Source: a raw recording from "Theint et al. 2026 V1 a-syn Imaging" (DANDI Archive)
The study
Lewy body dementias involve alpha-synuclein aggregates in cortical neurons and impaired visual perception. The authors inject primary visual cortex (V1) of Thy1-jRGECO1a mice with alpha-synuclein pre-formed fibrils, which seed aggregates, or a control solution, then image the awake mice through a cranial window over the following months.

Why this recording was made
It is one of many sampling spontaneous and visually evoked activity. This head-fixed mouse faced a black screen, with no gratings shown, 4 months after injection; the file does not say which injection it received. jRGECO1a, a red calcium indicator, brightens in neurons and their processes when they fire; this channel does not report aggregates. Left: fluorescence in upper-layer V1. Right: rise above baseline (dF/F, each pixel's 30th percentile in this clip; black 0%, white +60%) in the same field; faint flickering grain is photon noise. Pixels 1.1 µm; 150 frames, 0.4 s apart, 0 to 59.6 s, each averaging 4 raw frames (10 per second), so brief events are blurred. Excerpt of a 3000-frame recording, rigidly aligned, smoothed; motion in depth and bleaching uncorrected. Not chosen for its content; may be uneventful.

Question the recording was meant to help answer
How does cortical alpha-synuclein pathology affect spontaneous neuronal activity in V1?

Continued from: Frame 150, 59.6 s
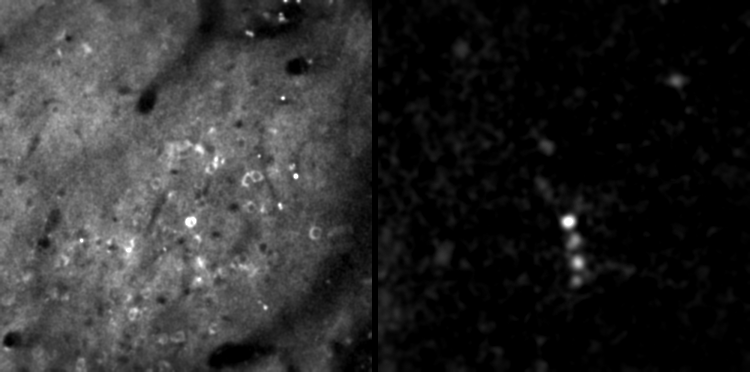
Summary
Neurons in upper-layer V1 fire within recurrent circuits that thalamic input and arousal can modulate. Spikes admit calcium, which brightens jRGECO1a in somata and dendrites until it is cleared. With no gratings shown, this V1 stayed active by passing firing among small, changing groups of neurons. It began sparse at 0.0 s, with about ten somata above baseline. The neuropil then rose broadly many times (2.4 to 3.6, 8.0 to 9.2, 13.2 to 14.0, 22.0 to 24.0, 33.6, 36.0, 46.0, 58.8 s; highest at 16.4 s, about 11%), probably through shared synaptic drive or arousal, and between rises it fell to deep lulls (0.8, 6.4, 12.4, 47.6 s). Each rise recruited selected cells, not all of them. Other cells fired strongly over a low neuropil signal, including a lower-left corner neuron at 24.4 s and the central ring-shaped neuron at 54.0 s. Several drops took only 0.4 s (14.4, 34.0 s). That fits calcium clearance, because the signal in Thy1-jRGECO1a mice halves in about 0.11 to 0.18 s (PMC6181368), and fixed bright spots kept their brightness across the drops. Small depth shifts cannot be excluded, but they are not needed to explain the swings.

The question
This movie does not answer how alpha-synuclein pathology affects spontaneous activity. The injection is unknown, the channel does not show aggregates, and there is no control or earlier recording of these cells. It does show what would have to be compared: sparse, cell-specific firing (0.0, 24.4, 54.0 s), broad neuropil rises (13.2 to 14.0, 33.6 s) and cells active together (1.2, 28.0, 33.6, 58.8 s). In another model, nine months after fibrils were injected into the striatum, somatosensory neurons showed more spontaneous activity and synchrony than controls (PMC8643497). Neurons in this field can still burst and be recruited together four months after injection, but that fits either treatment. One minute, with a baseline taken from the same clip, cannot establish whether activity is raised, reduced or normal.

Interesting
1. The central ring-shaped neuron bursts repeatedly (1.2 to 2.4, 11.6, 16.0, 44.0 to 45.2, 48.4, 54.0, 59.6 s). It is clearly active in about a quarter of the frames and does not follow the neuropil (correlation near zero), yet it tracks a neuron just below it (0.67). It may be driven by a local group rather than the whole population, or be unusually excitable. I am confident it repeats, but unsure why. Repeating this over all 3000 frames, then making a targeted patch recording, would test it.

2. Groups recur. Two neighbours above the centre rise together at 28.0, 30.8, 33.6 and 35.2 s and neither is seen to flare alone (correlation 0.66, above any time-shifted control). A second group, with the soma bearing the long curved process, its neighbours and an isolated upper-left neuron, flares at 1.2 and 58.8 s and partly at 44.0 to 45.2 s. They may share input or be connected. Confidence is moderate, with few events in one minute. Longer recordings would test the groups, and paired recordings or single-cell photostimulation the connections.

3. Several small, solid bright spots persist from 0.0 to 59.6 s without calcium transients. They are probably indicator held in lysosomes, as reported for jRGECO1a (PMC4846379, PMC6181368), or lipofuscin. Their stability is clear, their identity unproven. Emission spectra and lysosomal staining, with phospho-synuclein staining to check for aggregates, would test it.

